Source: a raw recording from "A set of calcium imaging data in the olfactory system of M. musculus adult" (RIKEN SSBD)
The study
In vivo two-photon GCaMP imaging of the adult mouse olfactory system (sensory neuron cell bodies, their axon terminals in glomeruli, mitral/tufted cells), comparing activity during nasal airflow and during odors at several dilutions.

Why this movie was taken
It is one trial of a concentration series of valeraldehyde, benzaldehyde and blank trials. The mouse is tracheotomized, with artificial sniffing at one cycle per 0.6 s (inferred). GCaMP3 reports calcium in mitral/tufted cells, probably their dendrites in glomeruli (inferred). Odor: valeraldehyde 1:8100, read from the file label. Stimulus times are not recorded; odor onset at about 55 s is inferred from other sampled trials, and odor offset is unknown. Both panels show the same 509 x 24 µm strip, 0.66 µm per pixel. Top: gray fluorescence, lightly smoothed. Bottom: dF/F against the mean of 48-53 s, 4 µm blur (black no change, red +30%, yellow +80%, white +150% or more, blue -25%, cyan -50%). 207 frames, 0.106 s apart, each the mean of 3 scans, covering 48.0-69.8 s of a 73 s recording. Motion and bleaching are not corrected, and detector offset is not subtracted. Nobody chose this trial for what it shows; it may be uneventful.

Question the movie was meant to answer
Does fluorescence in the strip change over time, with the sniff cycle or around the inferred odor time, and if so where, when and in which direction?

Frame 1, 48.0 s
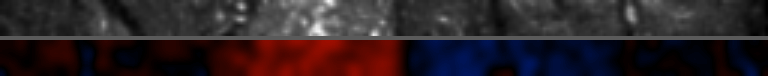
Mitral and tufted cells are the output neurons of the olfactory bulb. Each typically sends one apical dendrite into a single glomerulus, where it receives glutamate from axons of sensory neurons sharing one odorant receptor; local periglomerular and short-axon cells add inhibition. GCaMP3 in these cells reports calcium entering with synaptic drive and spiking, smoothed over a few hundred milliseconds. From other work, many sensory neurons respond to airflow itself as well as odor, so inhalation alone can pace glomeruli, each at its own phase. Here a tracheotomized mouse is sniffed artificially about every 0.6 s, and dilute valeraldehyde, expected near 55 s, will test what odor adds to that rhythm.

Before the odor, the bulb is already unevenly active. One bright, finely textured territory about 95 µm wide, the size of a glomerulus, sits about 14% above its own 48–53 s mean, with a weaker lift in the septum and the tissue flanking it, while the territory beside it is about 5% below its mean. The switch falls sharply at their shared anatomical border, which favors separate dendritic tufts over diffuse tissue movement. These could be opposite sniff phases, with lateral inhibition possibly contributing, or slow drift; one frame cannot decide. More distant territories are near baseline.

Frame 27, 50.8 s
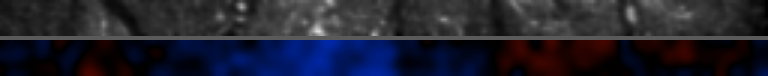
The bright glomerulus is following the sniff, so the slow drift I allowed for earlier no longer fits. Its calcium signal falls below its mean by 48.4 s, is low at 49.0 s, rises well above the mean again at 49.8 s and is low once more at 50.8 s. Folded on a 0.6 s cycle, these times agree: the highs share one phase, the lows another, and the climb seems to take about 0.2 s, with a slower fall. That is what a burst of airflow-driven input followed by calcium clearance and slow GCaMP3 decay would give.

Two territories away, another tuft is weakly high at 49.0 and 50.8 s, when the bright one is low, and low at 49.8 s. It therefore probably peaks a third to half a cycle later, through slower receptor input or inhibition; the movie cannot separate these. The fine texture stays in place, so pulsatile movement is less likely, though axial shifts remain possible. This is the pre-odor rhythm.

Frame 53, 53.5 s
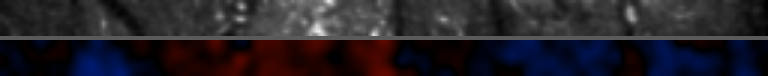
The airflow rhythm continues, and neighbouring glomeruli now look like members of a sequence rather than simple opposites. Folded on the inferred 0.6 s cycle, the bright tuft's calcium jumps from its trough (50.8, 52.6 s) to above its mean (52.1 s) within roughly 0.1 s of phase. It then falls more gradually through 53.5 and 51.2 s to low again at 53.1 s, supporting a brief input burst followed by slower clearance and GCaMP3 decay.

The tuft across the sharp border is low as the bright one rises, highest at 51.2 s and weakly high at 53.1 s, a lag of about a third of a cycle. The next territory stays raised later, at 53.1 and 52.6 s. Different receptor sensitivities to airflow and different inhibition could set these lags; calcium alone cannot separate them. The excursions remain modest, with no sustained departure from the rhythm, as expected before the inferred odor time.

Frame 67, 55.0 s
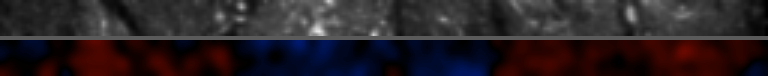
The bulb is still running its airflow rhythm, with no odor response yet at the inferred onset. The bright tuft is high at 53.5 and 54.0 s but low at 53.7, 54.2 and 55.0 s, while the tuft across the border is raised at 54.2 and 54.8 s, one 0.6 s cycle apart. The next territory stays raised at 55.0 s, and the one beyond also peaks late, near 54.4 and 55.0 s.

A narrow strip roughly 100 µm away on the other flank of the bright glomerulus shares that late phase and reaches about 10% above its mean, slightly more than before. Separated territories reaching high calcium together argue against a wave sweeping through tissue and suggest that each glomerulus has its own lag, probably set by receptor input and local inhibition.

The bright tuft's rise takes about 0.2 s and its fall about 0.3 s, so input still arrives faster than calcium clears, although that fall is brisk for GCaMP3. The tissue does not shift sideways over these cycles. Most excursions remain within their earlier range.

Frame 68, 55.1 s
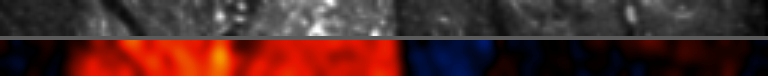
The first odor response probably begins here, riding on the inhalation. Between 55.0 and 55.1 s, calcium in the bright glomerulus jumps from about 4% below its mean to 27% above it, twice its earlier crests of about 13%. The adjoining tuft, about 70 µm wide and until now modulated by only 2–4%, climbs from near baseline to about 35%, and to nearly 50% at its edge beside the bright glomerulus. A strip about 30 µm wide on its other side, beyond a dark band that is probably a vessel, joins at about 20%. The bright tuft was due to rise at this phase, so airflow may supply part of its increase. The adjoining tuft shares that early phase, but its surge is many times its usual swing, which points to added valeraldehyde drive; the strip normally peaks late and breaks with its phase. Sensory axons probably released glutamate onto all three tufts together.

The tuft across the sharp border stays about 5% below its mean, and those beyond stay near baseline. That and the unmoved fine texture argue against whole-field movement. Low calcium across the border matches its usual phase and need not mean odor-evoked inhibition. One frame cannot yet show that the response repeats.

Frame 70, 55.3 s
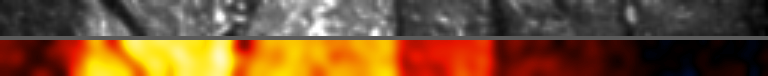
The odor-phase response is still building and now includes the tuft across the sharp border, in sequence. The early tufts gain most between 55.1 and 55.2 s and then slow. By 55.3 s the adjoining one reaches roughly 90–115% above its mean, the strip beyond it about 65% and the bright one about 65%. This slowing suggests that the input burst is passing its peak, though GCaMP3 lag blurs the timing.

The tuft across the sharp border goes from about 5% below its mean to 12% above it at 55.2 s, then to about 30%. It was low at 55.1 s because its turn had not come, so odor-evoked inhibition is not needed to explain that dip. It rises near its usual late phase but well beyond its earlier range, as if valeraldehyde were amplifying its drive. Slower receptor input or early local inhibition could set the delay.

Two more territories only begin to stir by 55.3 s, each about 11–12% above its mean: the one beyond the tuft across the border and the one at the far end past the strip. A blank trial shows rises of similar size at this time, so a change in the air stream may contribute. The response is therefore staggered as well as uneven.

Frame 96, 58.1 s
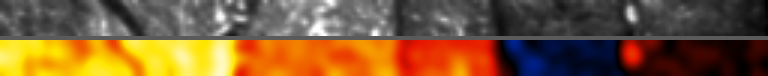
Valeraldehyde drive now persists across successive sniffs, supporting the odor reading. The early tufts and the one across the border are strongest at 55.6–55.8 s (adjoining about 120%, bright 85%, across the border 75%), then decline but stay raised through 58.1 s, at about 90% in the adjoining tuft and 40–50% in the bright one. Sensory axons probably release less glutamate after the first inhalations, through receptor adaptation or presynaptic inhibition. The adjoining tuft's sniff swing has grown severalfold, while the bright one's stays near ±11%.

The outermost territory is recruited last: it starts at 55.3 s and climbs with each sniff, to about 45, 95 and then 114% at 56.7 s. It crests late in each cycle, which delays it, and growing drive over sniffs adds to that.

Two territories past the tuft across the border respond only briefly, reaching about 22% at 55.4–55.5 s. The far one jumps as much in a blank trial, so that part is probably a change in airflow rather than odor. The nearer one then sinks: its cycle average is about 5% below its mean by 58 s, with troughs near 10% and its late sniff rhythm intact. Lateral inhibition or lost receptor drive could cause this; in other mice, suppressed mitral/tufted calcium nearly always came with reduced glutamate input [PMC8059884], favoring lost drive. A compact body at its edge, probably a juxtaglomerular soma, rises slowly to about 30–35%.

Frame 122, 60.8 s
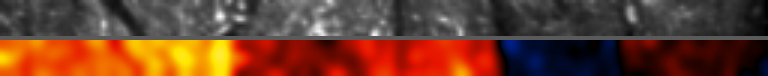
The valeraldehyde response is settling into a declining plateau, with calcium in each tuft still rising and falling at its own sniff phase. The bright glomerulus swings between about 20 and 40–45% every 0.6 s, low at 59.0 and 60.8 s and high at 59.4 and 59.9 s, so its plateau sinks while each inhalation still adds a similar increment. The tuft across its border swings more widely, between about 20 and 55%, low at 60.4 s and higher at 60.8 s. It still follows the bright one, but by only about 0.1 s instead of nearly 0.2 s before odor, as if stronger drive brought its spikes forward. Higher odor concentration is known to shorten response latency [PMC6306510].

Comparing times three cycles apart removes sniff phase. From 58.1 to 59.9 s, the last-recruited tuft loses most, about 80 to 60%, while the bright and adjoining tufts lose less. Receptor adaptation, presynaptic inhibition or falling odor concentration could each cause this; rhythmic input clearly continues.

The suppressed territory averages 5–7% below its mean, still with a late sniff rhythm, supporting modest sustained inhibition or lost drive. The presumed juxtaglomerular soma instead decays smoothly to near baseline by about 59.5 s, without obvious sniff rhythm. Its position and outline do not change while it dims, and the tissue beside it does not dim with it, which makes an axial shift less likely.

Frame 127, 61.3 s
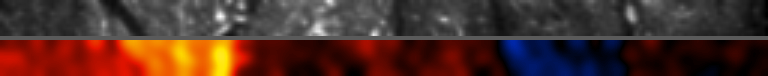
The odor drive probably begins to switch off here, within one sniff cycle, although the early tufts still answer the inhalation. The bright glomerulus climbs from about 20% above its mean to 38% between 60.8 and 61.0 s, mostly in the last 0.1 s, then falls to about 9% by 61.3 s. This fits a short burst of sensory-axon glutamate followed by calcium clearance, and its peak matches that of two cycles earlier. The adjoining tuft peaks about 0.1 s later, near 80%, and keeps about 55%.

The tuft across the border fails to repeat. Its crest near 61.1 s reaches only 21%, against 49% one sniff earlier, and it falls to 9%. The strip past the adjoining tuft does the same, 45% against 66%, then drops to about 23%. The last-recruited territory crests at 60.9 s near 54% and falls to 20%. Simultaneous loss in separate tufts suggests that the odor stream ended at about 61 s, some 6 s after it began; sister trials, including the blank, also change within a few tenths of a second of this time. Adaptation alone would hardly be so abrupt.

The suppressed territory only completes its usual swing, from about 4 to 10% below its mean and back to 6%, so whole-field dimming cannot explain the drop.

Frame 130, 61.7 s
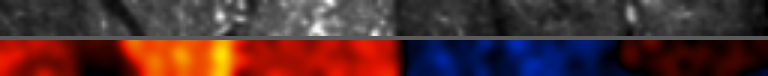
The next inhalation drives the two early tufts again, while the odor plateau beneath them keeps thinning. Calcium in the bright glomerulus bottoms out just above its mean at 61.4 s, then climbs to about 25% by 61.7 s. The adjoining tuft reaches its low of about 32% at 61.5 s, with 50% at its edge, and is rising at 61.7 s, so its roughly 0.1 s lag repeats.

The tuft across the sharp border runs the other way, from about 9% above its mean to 7% below, falling without pause. A trough is due at this phase and its depth is close to that of its pre-odor rhythm, so little odor-evoked elevation probably remains there, without yet needing new inhibition.

The strip past the adjoining tuft collapses with it, from about 23% to near baseline, whereas the outer territory only eases, holding near 25% until 61.5 s and then about 20%. These are probably separate tufts, as their different onsets and sniff phases also suggest. The suppressed territory swings between 4 and 9% below its mean, with no clear recovery.

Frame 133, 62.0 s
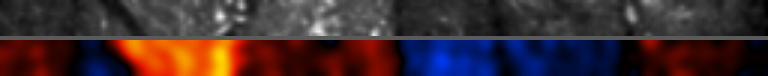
Airflow still delivers a burst of input to the two early tufts, but each burst is weaker as the odor response fades. The bright glomerulus holds near 24% at 61.7–61.8 s, against 38% at its 61.0 s peak, then falls to about 10% by 62.0 s. The adjoining tuft stays near 60% at 61.8–61.9 s, versus about 80% a cycle earlier, and has dropped to 46% by 62.0 s, so it still turns down later than the bright one. Departing odor, receptor adaptation or presynaptic inhibition could each shrink the bursts.

The tuft across the border sinks to about 13% below its mean. It stood about 9% above at 61.3 s and is well below one cycle later, so an ordinary trough no longer explains it; lost drive or inhibition now seems likely too.

The outer territory keeps falling, to about 10%, and the strip beside it slips to about 5% below its mean, neither with an inhalation peak. The suppressed territory deepens to about 12% below, then eases to 7%, as its own rhythm would produce, still without recovering.

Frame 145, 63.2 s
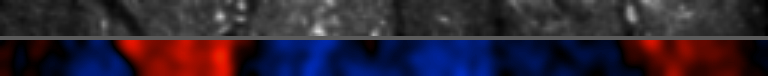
The odor drive is draining away over two more inhalations, returning the bright glomerulus to nearly its pre-odor range. Compared at nearly matching sniff phase (62.0, 62.6 and 63.2 s), calcium in the adjoining tuft falls from about 46 to 35 to 19%, and in the bright one from about 10% above its mean to 2% and then 9% below. Inhalation still lifts both, with crests of about 25% in the bright tuft near 62.3 s and 13% near 62.9 s, so sensory axons remain rhythmically active. Odor leaving the nose, receptor adaptation or presynaptic inhibition could explain the loss.

The tuft across the sharp border stays about 10–17% below its mean at every phase, with its sniff swing almost flattened, which strengthens the case for sustained inhibition or lost drive over an ordinary trough. The strip past the adjoining tuft settles about 9% below its mean, also without rhythm, while the outer territory fades to baseline. The originally suppressed territory eases to about 4% below once each sniff and sinks again, so it is still paced.

Beyond the presumed soma, the far territory is low at 62.4 and 63.0 s and raised by about 12% at 63.2 s, keeping its own airflow rhythm; uniform bleaching therefore cannot explain the decline.

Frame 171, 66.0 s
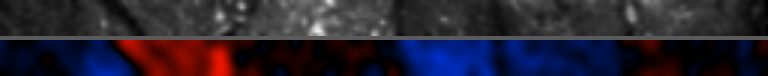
The odor-evoked elevation has shrunk to a small remnant, leaving airflow to pace most of the bulb. At nearly matching sniff phase (63.2, 65.0, 65.6 s), calcium in the adjoining tuft falls from about 19% above its mean to 7–9%, then changes little, while the bright glomerulus holds at about 8–12% below and still swings above its mean near 64.2 s and to about its mean at 66.0 s. The adjoining tuft's remnant, strongest at its edge beside the bright glomerulus, may reflect lingering odor, prolonged dendritic calcium or slow drift.

The originally suppressed territory now comes back to baseline at 65.0 and 65.6 s, when the bright one is low, and sinks about 8% again at 66.0 s. Its late crests never stopped; what recovers is the level they ride on, probably as inhibition relaxes or receptor drive returns.

The tuft across the sharp border stays 11–16% low at every phase, with only a faint rhythm, so its loss outlasts the odor by several seconds. The strip past the adjoining tuft stays about 9% low as well. Local bleaching could contribute, but the abrupt start of both dips near 61.5 s fits bleaching poorly.

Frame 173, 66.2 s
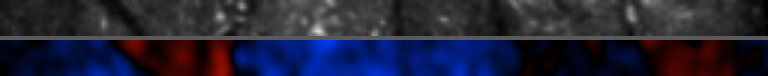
The bulb moves from the early to the late half of its airflow cycle here, and the order of glomeruli looks much as it did before odor. Calcium in the bright glomerulus falls from about its mean to roughly 13% below by 66.2 s, while the adjoining tuft drops from about 14 to 5%, with its edge going from 23 to 14%, as their inhalation burst ends and calcium clears. Over the same 0.2 s the originally suppressed territory climbs from about 8% below to near baseline, and the far territory beyond the presumed soma rises to about 5% above. Opposite changes with unmoved texture argue against dimming or bulk movement.

The pattern closely matches 65.6 s, one sniff earlier. That repeat strengthens the idea that the suppressed territory again reaches its airflow peak. The adjoining tuft's remnant is slightly smaller than at that time, so it is probably still draining, though slow drift cannot be excluded. The tuft across the sharp border stays 11–14% low, with little rhythm here.

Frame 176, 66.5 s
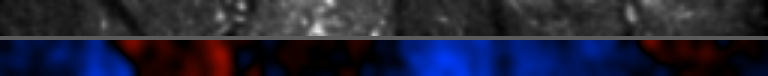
A new inhalation burst is reaching the bulb, and the early tufts repeat their old order. Calcium in the bright glomerulus bottoms out at about 15% below its mean by 66.3 s, then climbs to its mean by 66.5 s. The adjoining tuft keeps falling until 66.4 s before starting up, to about 4% overall and 14% at its edge, preserving its roughly 0.1 s lag. Its trough now touches its mean, against about 32% at 61.5 s, so little sustained odor elevation remains.

The later territories are leaving their peaks. The far one is highest at 66.3–66.4 s, about 10% above its mean, and then fades, while the originally suppressed one slides from near baseline to about 10% below. The tuft across the sharp border deepens from about 11 to 17% below as the bright glomerulus rises, so a small airflow rhythm persists there, riding on a lowered level. Staggered receptor input or lateral inhibition could produce this opposition.

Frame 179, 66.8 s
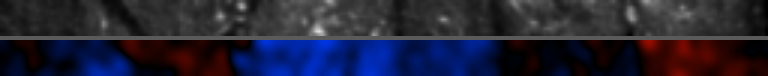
The bulb completes another airflow cycle, passing activity from the early glomeruli to the late ones. Calcium in the bright glomerulus falls steadily from about its mean to 15% below by 66.8 s, as its brief inhalation burst ends and calcium clears. The adjoining tuft still gains at 66.6 s, reaching about 12%, with 20% at its edge, then falls to roughly 4%, so its 0.1 s lag persists.

The originally suppressed territory climbs gradually from about 10% below to near baseline. Beyond the presumed soma, the far territory instead stays near baseline through 66.7 s, then jumps to about 8%, suggesting a sharper burst of input. The tuft across the sharp border eases from about 17 to 9% below before dipping slightly, still opposing the bright one.

The 66.8 s pattern closely matches 66.2 s, one sniff earlier, including a similar remnant in the adjoining tuft. Airflow, rather than changing odor drive, therefore explains most of this interval.

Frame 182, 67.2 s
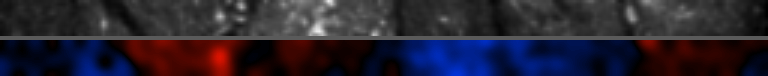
The next inhalation reaches the bulb, and the glomeruli hand over in the usual order. Calcium in the bright glomerulus stays about 15% below its mean through 66.9 s, then jumps to about its mean within roughly 0.1 s and gains little more, as expected if sensory axons release a brief, synchronized burst of glutamate. The adjoining tuft fades to baseline at 66.9 s and climbs to about 10% by 67.2 s, lagging as before. Its edge beside the bright glomerulus reaches about 20%, perhaps a more strongly driven dendrite or juxtaglomerular cell.

As the bright glomerulus jumps, the tuft across the sharp border deepens from about 10 to 15% below its mean. The far territory peaks at 66.9 s near 14%, about one sniff after its last peak, then wanes, while the originally suppressed territory sinks to about 7% below. Lateral inhibition or staggered receptor input could explain this opposition; airflow still accounts for the pattern, without renewed odor drive.

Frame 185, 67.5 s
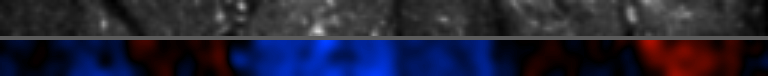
The inhalation burst ends and activity passes to the late glomeruli, the same airflow order as one sniff earlier. Calcium in the bright glomerulus starts falling at once, from just above its mean to about 16% below by 67.5 s, no deeper than its recent troughs, so its drive and baseline are holding. The adjoining tuft holds near 10% through 67.3 s before fading toward baseline, so its lag persists. Its stronger edge fades with it, from about 20 to 5%, as expected for a dendrite or cell sharing its sniff-locked input.

The originally suppressed territory climbs from about 7% below to baseline by 67.4 s, while the far territory waits near 3% and then jumps to 10% at 67.5 s, again suggesting a brief, late burst of receptor input.

The tuft across the sharp border eases only from about 13 to 8% below and is slipping again while the bright one is at its lowest, so simple reciprocal inhibition between these two explains little here.

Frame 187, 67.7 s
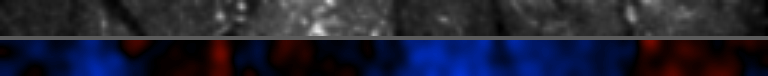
The next inhalation reaches the bulb on schedule, about one sniff after the jump near 67.0 s. Calcium in the bright glomerulus climbs from about 16% below its mean to its mean in two similar steps over 0.2 s, most likely as sensory axons release another burst of glutamate. Peak and trough both match the previous cycle, so the airflow drive here is steady.

The adjoining tuft reaches its low at 67.6 s and is only starting to rise, so its lag persists. Its edge beside the bright glomerulus turns at the same time but has already climbed to about 9%, while the interior has gained only 1–2%; a dendrite or juxtaglomerular cell there probably receives the same input more strongly rather than earlier.

The late glomeruli decline together: the originally suppressed territory falls from baseline to about 9% below, and the far one from 10% to about 4% above. The tuft across the sharp border deepens from about 10 to 14% below, again opposing the bright one through inhibition or a later input phase.

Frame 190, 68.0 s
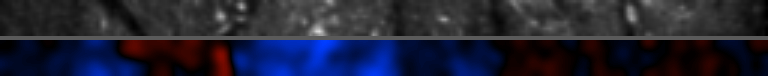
The bulb finishes its inhalation burst and passes activity to the late glomeruli, on the usual 0.6 s schedule. Calcium in the adjoining tuft jumps from near baseline to about 10% at 67.8 s, with 24% at its edge, holds for 0.1 s and then fades. The bright glomerulus, already past its rise, stays near its mean at 67.8 s and then falls to about 15% below by 68.0 s, so the lag between them persists.

The tuft across the sharp border eases from about 14 to 5% below its mean, beginning while the bright one is still near its peak. Release from that neighbour's inhibition therefore seems unlikely to start the rise; its own late receptor input fits better. This is its shallowest level since about 61.6 s, so its airflow crests are growing back, and bleaching alone could not reverse.

The originally suppressed territory climbs slightly above its mean, supporting recovery of its airflow peak. The far territory wanes and has not yet made its late jump.

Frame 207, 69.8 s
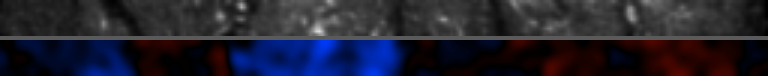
The bulb ends the movie back on its sniff rhythm, alternating between early and late glomeruli over three more sniffs. Calcium in the bright glomerulus returns to about its mean at 68.3, 69.0 and 69.5 s and sits about 13–17% below at 68.6, 69.2 and 69.8 s. The originally suppressed territory does the reverse, about 6–9% below and then slightly above baseline. The lags match those before odor: about 0.1 s for the adjoining tuft, now within a few percent of its mean, and 0.2 s for the tuft across the border.

That tuft still dips to about 14–16% below its mean as the bright one rises, but its crests reach about 4% below at 69.2 s and baseline at 69.8 s. Its late airflow peak is therefore recovering, probably as inhibition relaxes or receptor input returns, though its average is still about 8% low. The strip past the adjoining tuft instead stays 7–11% low at every phase, from lingering inhibition, lost drive or local bleaching. Valeraldehyde thus added a transient, selective response to a sniff rhythm that outlasted it.

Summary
Mitral and tufted cells receive sensory-axon input in their glomerular tufts, where local interneurons shape it. From 48.0 to 55.0 s, artificial sniffing paced this system: the bright glomerulus swung by about 11% either way every 0.6 s, its neighbour across the sharp border followed about 0.2 s later, and others peaked later still. At 55.1 s, probably as valeraldehyde arrived, the bright glomerulus, the adjoining tuft and a strip beyond it surged on an inhalation. The tuft across the border joined by 55.3 s; crests came at 55.6–55.8 s, near 85, 120, 100 and 75%. The outermost territory grew over three sniffs to 114% at 56.7 s. Two territories on the other side rose only briefly, by about 22% at 55.4–55.5 s; the nearer then sank to about 5–7% below its mean without losing its rhythm. The plateau declined slowly, then odor drive failed at about 61 s: the strip and the tuft across the border collapsed within a sniff or so to 9–14% below their means, while the adjoining tuft drained over several seconds. The sniff rhythm continued to 69.8 s, with the tuft across the border recovering late and the strip staying low.

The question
Yes, calcium changes with both the sniff and the inferred odor time. Staggered phases in neighbouring glomeruli (48.0–55.0 s, and again 66.0–69.8 s) show the rhythm clearly. Calcium rises selectively from 55.1 s, far beyond the earlier range by 55.3 s, and the drive ends near 61 s; at 62.0 s the adjoining tuft is still high while two territories are below their means. Sharp borders, sideways shifts below 0.2 µm and opposite signs argue against bulk movement, though not every axial shift. A blank trial helps with cause: it lacks the large rises, yet the air stream changes there too between about 55 and 61 s. The bright glomerulus then falls about 30% and nearly loses its rhythm, while its neighbour across the border and the far territory keep theirs. So this glomerulus may follow trace odor in the background air rather than airflow alone, and its rise here comes on top of losing that input. The far territory's brief jump occurs in the blank as well and is probably not odor. Unrecorded valve times, uncorrected bleaching and detector offset still limit slow trends and absolute percentages.

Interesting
1. The tuft across the sharp border followed the bright one by about 0.19 s before odor, 0.11 s during odor and 0.2 s or more afterward; valeraldehyde 1:2700 shows the same shortening. Stronger receptor drive may advance its spikes, as higher concentration shortens latency in other work [PMC6306510]. Confidence in the shift is fairly high, in its cause low. Imaging sensory terminals alongside the tufts over a range of concentrations would test this.

2. The tuft across the border went from about 38% above its mean to 14% below it within about a second of 61 s, stayed low for about 6 s with little rhythm, then began to recover; 1:2700 repeats this undershoot. It suggests delayed inhibition or depressed receptor drive after odor. Reduced glutamate input accompanied nearly all suppressed mitral/tufted responses in one study [PMC8059884], which favors the latter. Confidence is good for the event, low for cause. Imaging glutamate and calcium together, with local block of GABA receptors, would separate these.

3. A compact body, probably a juxtaglomerular soma, rose slowly to about 30–35% by 58.0 s and decayed by about 59.5 s without obvious sniff rhythm or change of outline. It might be an interneuron or external tufted cell integrating over sniffs. Confidence is low, because 1:2700 gave a smaller, shorter rise. Repeated trials with cell-type labels would test it.

